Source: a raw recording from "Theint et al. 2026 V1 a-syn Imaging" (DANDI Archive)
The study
Lewy body dementias involve alpha-synuclein aggregates in cortical neurons and impaired visual perception. The authors injected primary visual cortex (V1) of Thy1-jRGECO1a mice with alpha-synuclein pre-formed fibrils, which seed aggregates, or a control solution, and imaged the awake mice through a cranial window over the following months.

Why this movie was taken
It is one of many recordings made to compare spontaneous and visually evoked activity. Mouse 969, awake and head-fixed, faces a black screen 4 months after injection; the file does not say which injection it received. Upper layers of V1; depth not given. jRGECO1a brightens in neurons and their processes when they fire; it does not report aggregates. Left: fluorescence, fixed contrast. Right: same field, dF/F above each pixel's 30th percentile in this clip, black 0% to white +69%; faint flickering grain is photon noise. Pixels 1.1 µm. The clip is an excerpt (raw frames 298-897 of 3000, 10 Hz); four raw frames are averaged per frame, so 150 frames about 0.4 s apart cover 0 to 59.6 s. Frames are rigidly aligned and smoothed; motion in depth and bleaching are uncorrected. No stimulus events. Nobody chose it for its content; it may be uneventful.

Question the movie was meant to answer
Which neurons or processes in this field change in fluorescence without patterned visual stimulation, when, how often, and together or separately?

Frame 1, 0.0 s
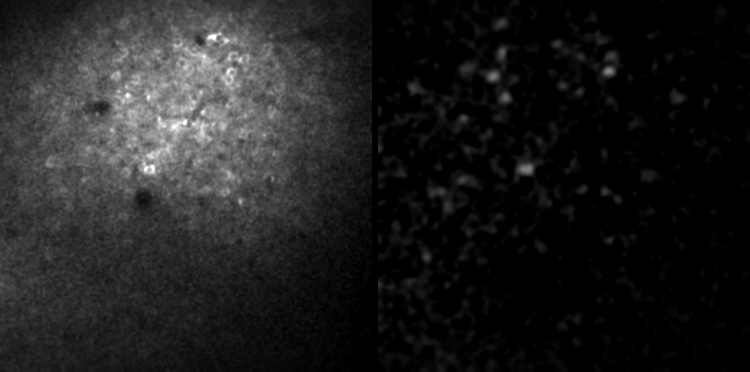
Upper-layer V1 is a dense network of excitatory and inhibitory neurons. Thy1-jRGECO1a mainly labels excitatory pyramidal cells, and here their cytoplasm shows as rings around dim nuclei, set in a hazy neuropil of dendrites and axons. The round dark gaps are probably blood vessels crossing the plane, since plasma and blood cells carry no indicator. When a neuron spikes, voltage-gated channels admit calcium, which binds jRGECO1a and brightens it within tens to hundreds of milliseconds. In layer 2/3 of V1 in Thy1-jRGECO1a mice the signal then halves in about 0.11–0.18 s (PMC6181368), so a cell can fall back to baseline within one or two of these 0.4 s frames, and a longer signal implies continued spiking. Without patterned input, V1 still fires, driven by recurrent connections, thalamic input and behavioural state such as running or arousal. The recording asks how sparse or shared that firing is; alpha-synuclein aggregates could alter it, but this mouse's injection is unknown and the indicator cannot show aggregates.

At the start, activity is sparse and modest. The bright ring-shaped soma near the lower edge of the well-labelled region is raised above its own baseline, as are a few small spots among the upper cells, one of them over another ring-shaped soma. Most other cells and the neuropil sit near baseline. One frame cannot tell whether these signals are rising, decaying, or coordinated.

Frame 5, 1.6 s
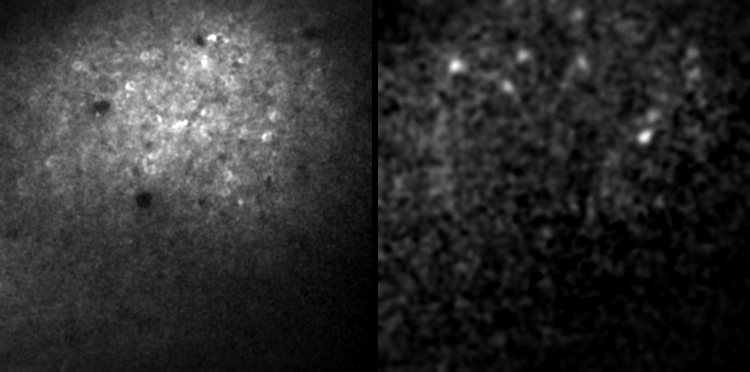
Different neurons carry the signal from one moment to the next, and the stretch ends with a brief rise shared by several cells and the neuropil. The ring-shaped soma near the lower edge of the well-labelled region stays raised for about 1.2 s, weakens slowly and is near baseline by 1.6 s; this indicator decays faster than that, so the cell probably kept spiking. A cell near the lower vessel gap is raised for about 0.8 s and then falls. By 1.6 s several other somata jump up together within one frame, brightest at the upper left and on the right flank.

The neuropil haze rises at the same moment by about 6% in the well-labelled tissue and only about 2% in the dim tissue, which suits a shared input or arousal signal reaching labelled neurites. The fine dark line, the vessel gaps and the inactive cells keep their appearance from 1.2 to 1.6 s, so a focal shift is not needed to explain the coactivation. The upper rings and lower soma that fade are cells whose calcium signal is ending. One coincidence still cannot show that these cells are linked.

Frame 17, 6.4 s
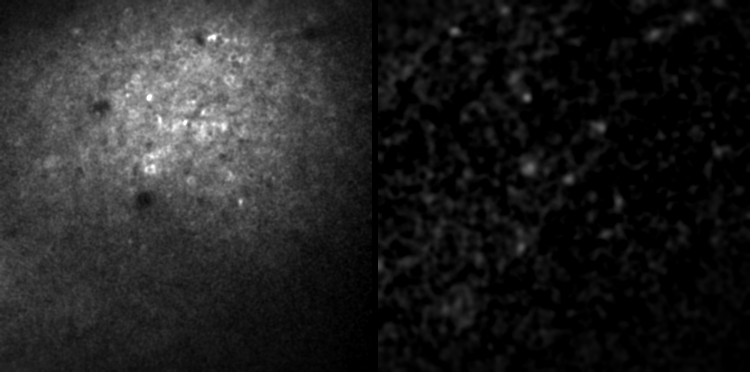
The network keeps passing activity between small, changing sets of neurons. The group raised at 1.6 s is near baseline by 2.4 s, so its shared rise was brief.

The clearest new event is a soma at the far right flank, which is strongly raised from 2.8 to 4.0 s, halves by 4.4 s and is near baseline by 4.8 s. A plateau of more than a second, in an indicator that decays within a few hundred milliseconds, points to sustained or repeated spiking, with calcium clearance only at the end. A compact spot beside the upper end of the fine dark line rises with it at 2.8 s but lingers, weaker, to 4.8 s; it could be a small soma or a dendrite in cross-section. Two cells in the dim lower-left tissue are up at 3.2 s, and two others below the labelled centre at 4.0 s, so the onsets are staggered and only partly overlap.

At 4.8–5.6 s the haze rises with few bright somata, then falls by 6.4 s. It rises as much in dim tissue as in labelled tissue, so shared neuropil input and a change in illumination or detection both remain possible.

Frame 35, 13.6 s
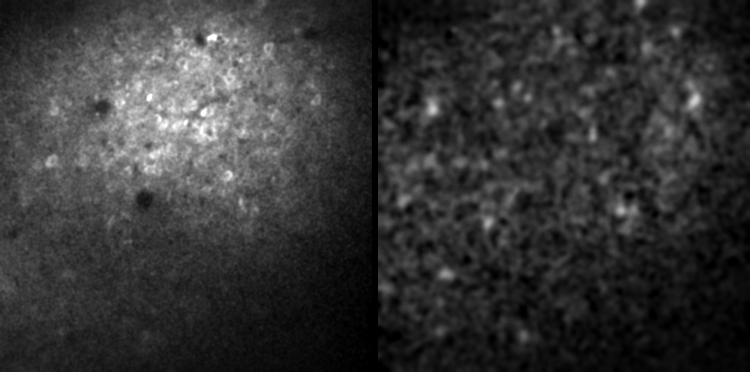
Activity now passes through small groups and single cells, each strongly raised cell returning near baseline within about a second, consistent with brief spike bursts followed by calcium clearance. At 7.6 s two close neighbours near the left vessel gap are up with a third cell across it; shared input is possible, but one coincidence cannot show it. A cell beside the upper vessel gap leads at 10.0 s. The lower-edge soma fires strongly again at 10.8–11.2 s, so some cells recur, and a nearby ring-shaped soma follows at 11.2 s. At 12.0 s several distant cells peak together: one on the right flank, one below the labelled centre, one left of the fine dark line and one in the lower-left tissue.

At 8.8 s nearly every pixel, even in dim tissue, drops by about 14% for a single frame, while the cells stay visible and the landmarks stay in focus. In other work V1 neuropil fluctuates coherently over at least 200 µm (PMC5519560), so a real neuropil lull is possible, as is a change in illumination or detection.

By 13.6 s haze rises field-wide, with somata on both flanks and a pair below the labelled centre, as shared input would produce, although the dim tissue brightens almost as much.

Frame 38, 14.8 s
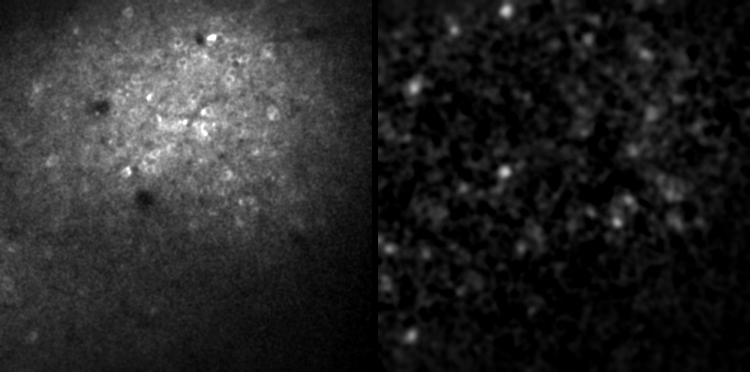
The raised activity at 13.6 s breaks up into staggered single-cell events instead of building into a shared burst. The cell left of the left vessel gap falls by 14.0 s, when an upper ring-shaped soma leads, with another upper soma to its left nearly as strong; both weaken at 14.4 s and have faded by 14.8 s. A pair on the lower right flank also rises at 14.0 s. At 14.4 s one member persists beside a newly active cell, which is the strongest signal in the field for that single frame, and all three then weaken.

Three well-separated cells, on the far left flank, at the top edge and above and left of the lower vessel gap, are up together at 14.4 and 14.8 s, the top-edge one having started at 14.0 s. Their similar timing could reflect common input or chance.

The haze drops sharply by 14.8 s, even in dim tissue, while these cells remain raised. Reduced neuropil input may contribute, but such a broad fall could also be a change in illumination or detection. The isolated somata are the firmer evidence of local firing.

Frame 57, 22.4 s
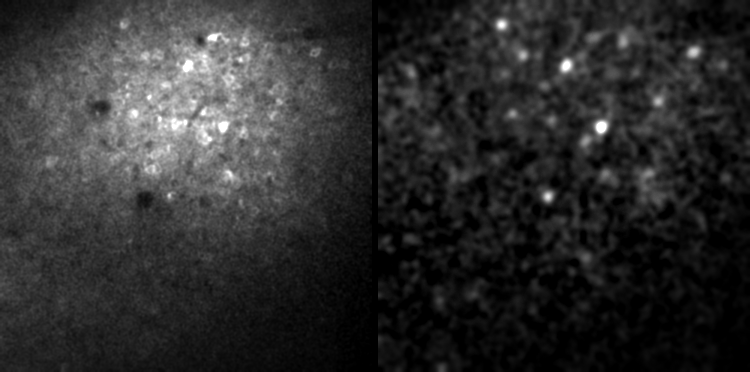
The network passes through a lull and then recovers with a local rise in neuropil activity and separate firing events. The three cells raised at 14.8 s fade or return to baseline by 16.0 s, when other somata lead, including one in the dim tissue below the lower vessel gap; two more, right of the lower vessel gap and between the vessel gaps, peak at 16.4 s. From about 15 to 19 s nearly the whole field is low, deepest at 17.6 s, even in poorly labelled tissue. Less recurrent or arousal-related drive could quiet both somata and neuropil, but a change in illumination or detection could cause so uniform a drop and hide weak transients.

From 20.0 to 22.4 s haze rises by roughly 8–13% in the well-labelled tissue but only about 2–5% in the dim tissue, which is better explained by calcium entering labelled neurites than by a general brightness change. About ten somata are up at 21.2 s. A right-flank soma is strongly raised at 21.2–21.6 s but near baseline by 22.4 s, when an upper soma and one just right of the fine dark line dominate, with another right of the lower vessel gap. The dark-line soma was weakly raised at 20.0 s, down at 21.2 s and climbing again by 22.0 s, suggesting separate spike bursts. Shared drive with staggered somatic timing fits this recovery best.

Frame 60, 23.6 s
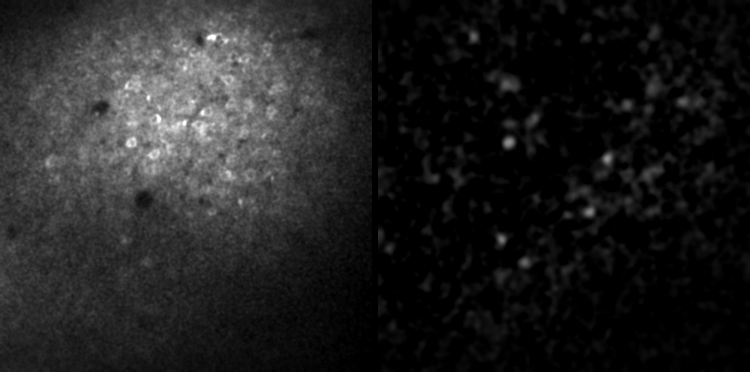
The network hands activity over again: the cells that led at 22.4 s drop out, and a few weaker ones follow at different times. The upper soma and the one right of the fine dark line are about halved at 22.8 s and near baseline by 23.2–23.6 s, a fall fitting calcium clearance after a spike burst. The far upper-right ring falls faster, to a fifth of its signal by 22.8 s, which still fits an indicator whose signal halves in 0.11–0.18 s in these mice (PMC6181368); its ring fades from view simply because the cell is dim when it is not firing. A close pair on the lower right flank peaks at 22.8 s. A cell below the labelled centre leads at 23.2 s and fades, while a ring-shaped soma between the two vessel gaps builds to 23.6 s, joined by weak signals below the lower vessel gap.

Haze falls field-wide, but the fine dark line, vessel gaps and inactive cells look the same from frame to frame, so the handover reads as real, staggered firing and not as a change of focus.

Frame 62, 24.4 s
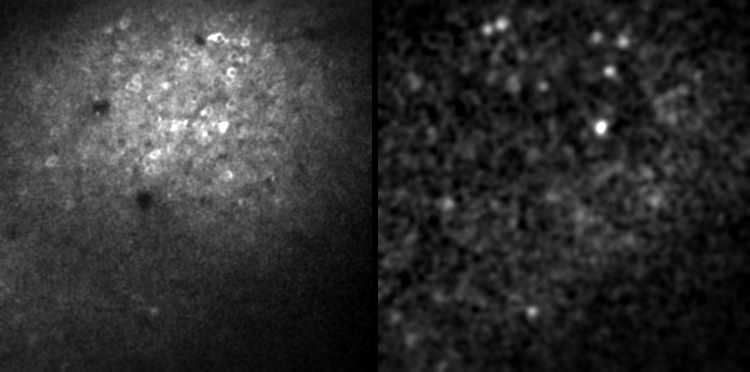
A local group of neurons gives way to one strongly active cell. At 24.0 s about six somata at the upper left rise together, and most fade within one frame, although a neighbouring pair at the top stays up at 24.4 s. Shared local input could recruit such a cluster. Their rings stand out because calcium brightens cytoplasm that is dim at rest, and the vessel gaps, dark line and inactive cells do not change, so the cluster is better read as brief local coactivation than as tissue moving into focus.

The firmest firing event is a soma right of the fine dark line, the same one that led at 22.4 s, weakly raised at 24.0 s and by far the strongest at 24.4 s, filled instead of ring-like. That steep rise in one cell suggests a second spike burst about 2 s after the first.

Weaker somata on the upper right and one far below in dim tissue rise too, as haze returns field-wide. The ring between the vessel gaps has meanwhile faded, as a modest transient should.

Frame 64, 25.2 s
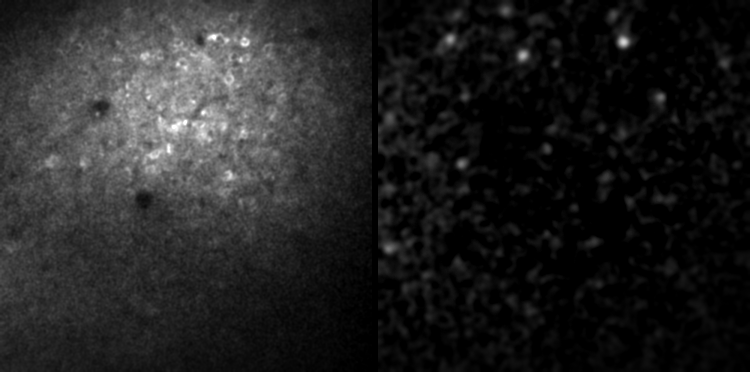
The strongest firing passes from one neuron to another with an overlap. The soma right of the fine dark line is only slightly dimmer at 24.8 s and then drops to a faint signal by 25.2 s, so it probably kept spiking for part of that time before calcium was cleared. As it declines, an upper-right soma that was weakly raised at 24.4 s becomes the brightest in the field and fills in at 24.8 s, then weakens to a ring by 25.2 s. That sequence fits a second brief spike burst, and the handover alone does not show that the two cells are connected.

An upper-left pair appears at 24.8 s, replacing the pair at the top; one member stays up at 25.2 s, joined by a soma further left and weaker ones on the right flank and below the left vessel gap.

By 25.2 s haze collapses, least along the left side, and several central cells that had been active return to baseline. The dark line and inactive cells do not change, so a change of focus is unlikely. The fall therefore reflects less neuropil activity, a change in illumination or detection, or both.

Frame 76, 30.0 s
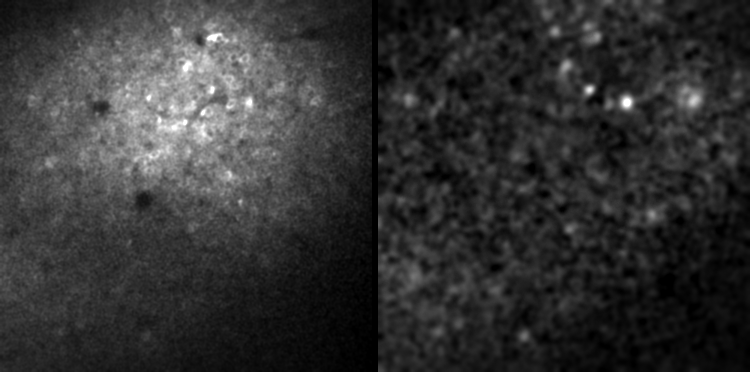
The network goes quiet, then resumes firing in small, changing groups. At 25.6–26.0 s the cells active at 25.2 s drop near baseline, but so does almost every pixel, so a change in illumination or detection may hide some firing. At 26.8 s an upper-left soma is raised again, alongside one above the lower vessel gap; the first could be firing anew or only reappearing as the field-wide dip lifts.

A soma on the lower right of the labelled region rises at 27.6 s with a right-hand neighbour that outlasts it to 28.4 s; it is not the lower-edge soma that led earlier, which stays near baseline. Their overlapping but unequal signals fit separate spike trains under partly shared input.

After few cells stand out at 29.2 s, a soma right of the fine dark line is already strongly raised at 29.6 s and strongest at 30.0 s, joined then by a compact spot near the line's upper end and weaker upper cells. A broader right-flank patch, over the far-right soma that fired at 3 s, rises with the spot, as it did then. Haze rises even in dim tissue at 30.0 s, but the somata far exceed it and inactive cells stay unchanged, so this brief coactivation is probably real firing.

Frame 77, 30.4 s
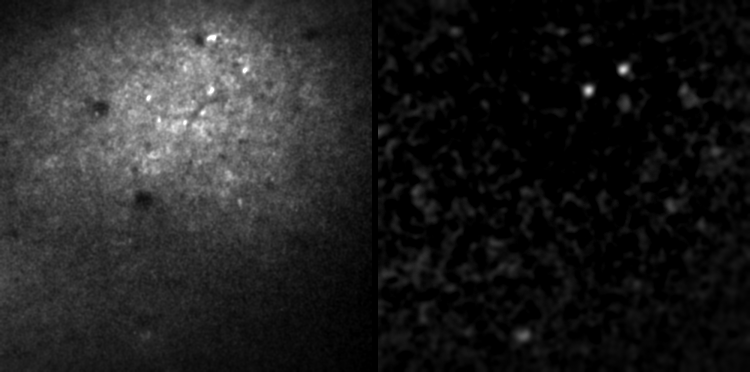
Activity narrows from the loose group at 30.0 s to two strong local sources, so that coactivation was brief. The soma right of the fine dark line falls from strongest in the field to about a fifth of its signal within 0.4 s, and the right-flank patch and upper cells also fade. That is quick but within the decay known for this indicator in these mice, where the signal halves in 0.11–0.18 s (PMC6181368), so spiking in these cells probably stopped early in the frame. Haze falls too, more in the well-labelled centre than in dim tissue, as expected if activity in labelled neurites also dropped.

The compact spot near the dark line's upper end stays strongly raised, suggesting continued spiking. A new compact source appears up and to its right, against the falling haze; it could be a small soma or a dendrite starting a spike burst. A cell far below, in dim tissue, also stays up modestly. Staggered onsets and unequal durations argue against one shared burst.

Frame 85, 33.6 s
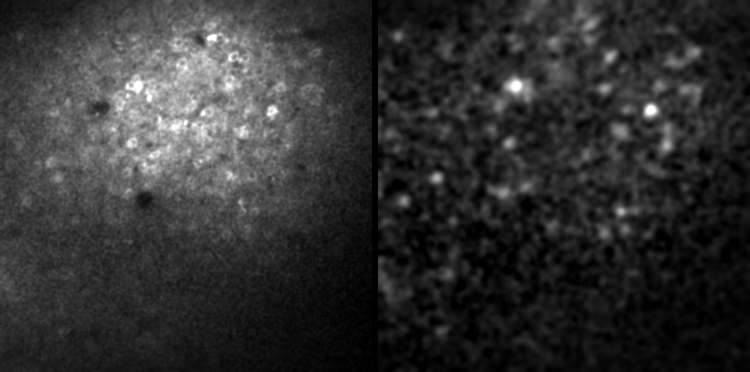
The network recruits two separated sets of neurons in turn, and the second rises again within about a second and a half. After a field-wide dip at 30.8 s, the compact spot by the dark line and the far-right soma fire strongly together at 31.2 s with an upper cell. They had also risen together at 2.8 and 30.0 s, so a repeated shared drive to this pair is likely.

At 31.6 s a ring-shaped soma upper right of the line is raised, and by 32.0 s an upper-left soma, another below it and a right-flank soma are strongly raised, with a weaker neighbour nearer the centre. Their rise as the haze falls favours near-coincident firing over a general brightness change. All three fade by 32.8 s, as calcium clearance would predict, then climb together again from 33.2 s, when a far-left cell peaks.

At 33.6 s the upper-left and right-flank somata are as strong as before and the third is up more weakly, with haze higher in labelled than in dim tissue. Two joint rises make partly shared input likely, though they cannot prove a connection. The inactive cells change slightly between 32.8 and 33.2 s, so a small focal change may have altered some amplitudes.

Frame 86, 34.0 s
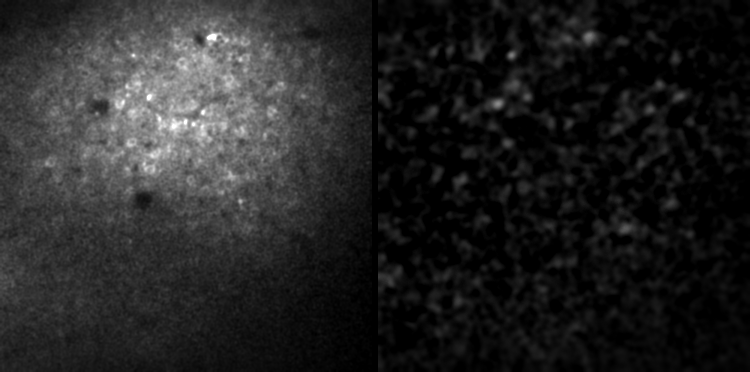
The joint rise at 33.6 s ends as abruptly as it began. The upper-left and right-flank somata both fall to about a quarter of their signal within 0.4 s, so their decline is matched as well as their rise, and the third member fades with them. A fall of this size is what calcium clearance should give if spiking stopped soon after 33.6 s, because this indicator's signal halves in 0.11–0.18 s in these mice (PMC6181368). A pair of rings at the top and faint rings on the upper right dim at the same time, as cells do when their brief transients end. The vessel gaps, dark line and inactive cells keep their appearance, so no focal change is needed, and the case for common drive to these cells stands.

Haze drops too, by about 11% in the labelled tissue and only 2–3% in the dim tissue, consistent with shared activity in labelled neurites switching off. Against that fall, the soma beside the upper vessel gap and two small upper-left sources stay weakly raised and are probably firing modestly.

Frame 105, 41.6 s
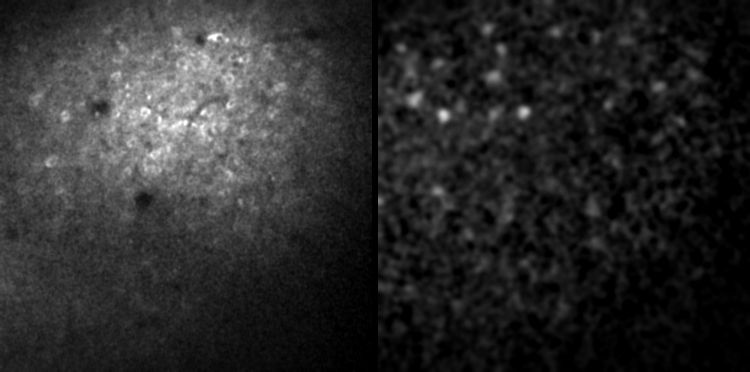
A few neurons fire strongly in turn, and several repeat before a looser group appears on the left. At 34.8 s the three somata that rose together at 32.0 and 33.6 s are up again together, with a far-left cell strongest, which strengthens the case for drive they share. By 35.2 s a soma above and left of the fine dark line is the brightest in the field, with another right of the line. The first is near baseline by 36.4 s, when a separate compact spot just below it is weakly raised, then rises again to 37.6 s, which suggests two spike bursts. The right-flank soma of the trio is near baseline at 36.0 s and up again, alone, at 36.4 s, against a field-wide dip, so its coupling to the others is only partial.

Activity then thins, but single cells still fire: an upper-right soma at 36.8–37.2 s and again at 40.0 s, and an upper-left cell strongly for one frame at 38.4 s. By 41.6 s two somata left of the left vessel gap and one between the gap and dark line rise with weaker upper cells. Haze rises gently and the inactive cells do not change, so brief coactivation under shared input is a reasonable reading.

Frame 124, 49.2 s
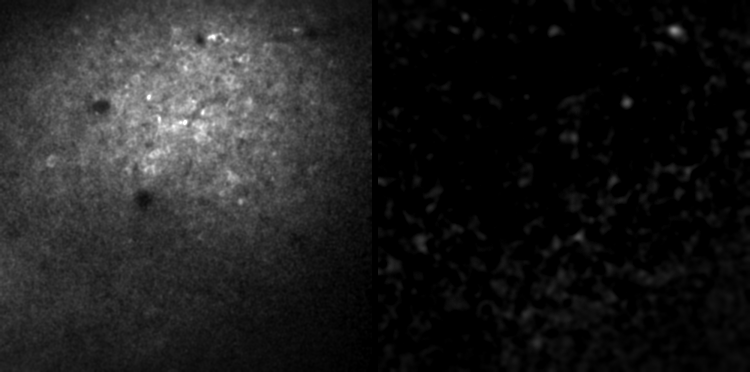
The network passes its strongest firing among separate neurons until a tight local group fires together, between two lulls. At 42.4–42.8 s nearly every pixel drops, even in dim tissue, while a far upper-right ring-shaped soma stays raised. A far-left cell peaks at 43.2 s. A soma just right of the left vessel gap leads at 44.0–44.4 s, with a weaker pair below the dark line, and is near baseline by 45.6 s.

The two somata left of that gap are raised again at 45.6 s beside a strong far-right soma; their repeated pairing, with no change in the inactive cells, suggests some common drive. A lower-right soma at 46.4 s and a filled soma near the lower edge at 46.8 s follow.

The main event comes at 47.2 s, when three somata between the left vessel gap, the dark line and the lower vessel gap become intensely bright within one frame. Two stay strong at 47.6 s, joined by the soma above the lower vessel gap and the far upper-right one, and all but the soma above the lower gap fade by 48.0 s. Near-synchronous bursts in close neighbours suggest shared local input. At 48.8–49.2 s the drop is deeper in labelled than in dim tissue, so reduced neuropil activity probably contributes to this lull.

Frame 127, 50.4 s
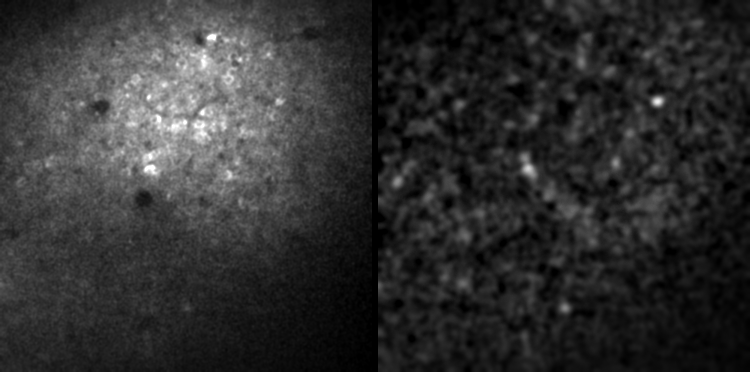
The network comes out of the lull with two neurons firing strongly almost together, then passes the lead to a third. The soma just above the lower vessel gap is weakly raised at 49.6 s and is the brightest cell, filled in, at 50.0 s, when a soma left of the fine dark line also peaks. Both were in the group that fired near 47.6 s. These steep local rises far exceed the returning haze, so spike bursts are likely, perhaps under shared input.

Their declines differ: by 50.4 s the first keeps about 70% of its signal as a ring beside a small neighbour, suggesting further spikes, while the second is down to about 40%, as simple calcium clearance would give. A right-flank soma strengthens as both fall, pointing to a separate, later spike train.

The upper-right source that resisted the lull fades over about a second, an ordinary decay. Haze is up even in dim tissue, so the weakest signals remain uncertain.

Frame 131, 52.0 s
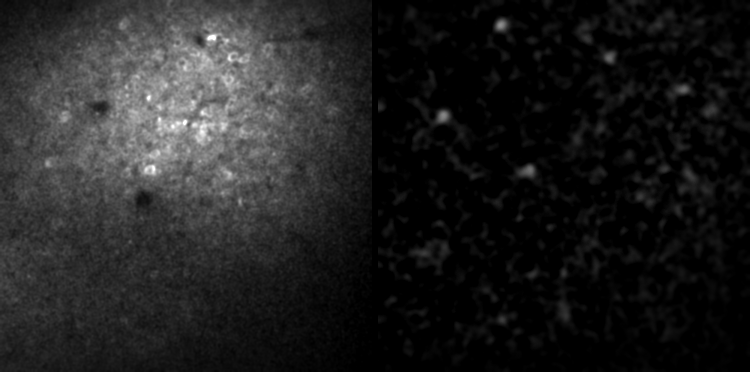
The network moves its strongest firing to a soma below and left of the upper vessel gap, then to scattered weaker cells. That soma rises at 50.8 s with another near the top edge, is filled in and slightly stronger at 51.2 s, halves by 51.6 s and is near baseline at 52.0 s. This graded, one-second course fits a spike burst followed by calcium clearance. The top-edge soma fades sooner as a different source at the edge peaks, so their firing overlaps only in part. In dim tissue, a cell at the far left is strongly raised for one frame at 50.8 s, and others below are raised weakly in turn.

Haze falls from 51.6 s, even in dim tissue. Against that fall, somata left of the left vessel gap and along the upper field are raised at 52.0 s. The soma above the lower vessel gap also returns after about 0.8 s near baseline, probably with renewed spikes. The inactive cells and vessel gaps keep their appearance, so these rises, though modest, are more likely local firing than a change of focus.

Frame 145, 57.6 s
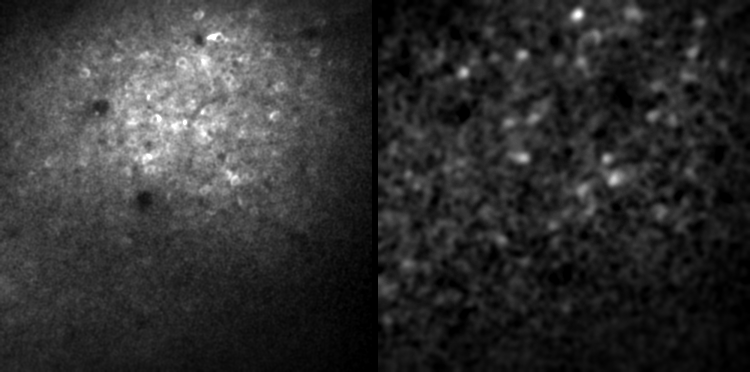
A few cells fire one after another until one neuron bursts strongly, then a looser group appears. The soma left of the fine dark line fires again at 52.4 s, and an upper cell at 52.8 s, as the soma above the lower vessel gap returns to baseline. Left of the left vessel gap, signal passes from one soma to a neighbour nearer the gap by 54.0 s, when a close pair left of the dark line is also raised. From about 52.8 to 56.8 s most pixels stay low, even in dim tissue, apart from a partial recovery near 56 s, so this is not secure silence.

The firmest event is an upper-left soma, raised at 55.6 s, by far the strongest and filled in at 56.4–56.8 s, and still raised at 57.2 s, while most other signals are weak. A signal lasting about 2 s in a fast indicator means sustained or repeated spiking. By 57.6 s it weakens against rising haze, as calcium clearance would predict.

A top-edge soma and cells right of and below the labelled centre now lead. Several of the latter were weakly raised at 55.6 s, suggesting recurrent firing. Inactive cells also change appearance between 57.2 and 57.6 s, so a small shift of focus probably adds to this coactivation.

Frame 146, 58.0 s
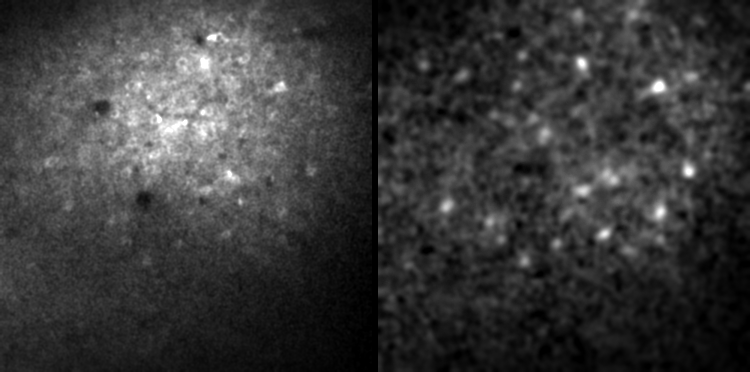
The network recruits more neurons at once than at any earlier moment, as the lead passes within 0.4 s to a widely spread set while those that led at 57.6 s weaken. The strongest is an upper-right soma, only faintly raised before and now filled in. A short raised streak runs from it toward the centre, probably a proximal dendrite sharing its calcium rise, though a neighbouring process could look the same. The soma below the upper vessel gap, already weakly raised, also climbs steeply, so spike bursts are likely in both.

Compact sources on the lower right flank, below the labelled centre and left of the lower vessel gap rise too, and haze reaches its highest level, about 16% above baseline in labelled tissue and 11% in dim tissue. Together these suggest a shared input or arousal signal. The top-edge and upper-left somata are only partly down, as decaying calcium signals should be, and inactive cells hold their appearance from 57.6 to 58.0 s, so the handover itself is not explained by a change of focus. The generalised haze could still inflate the weaker signals.

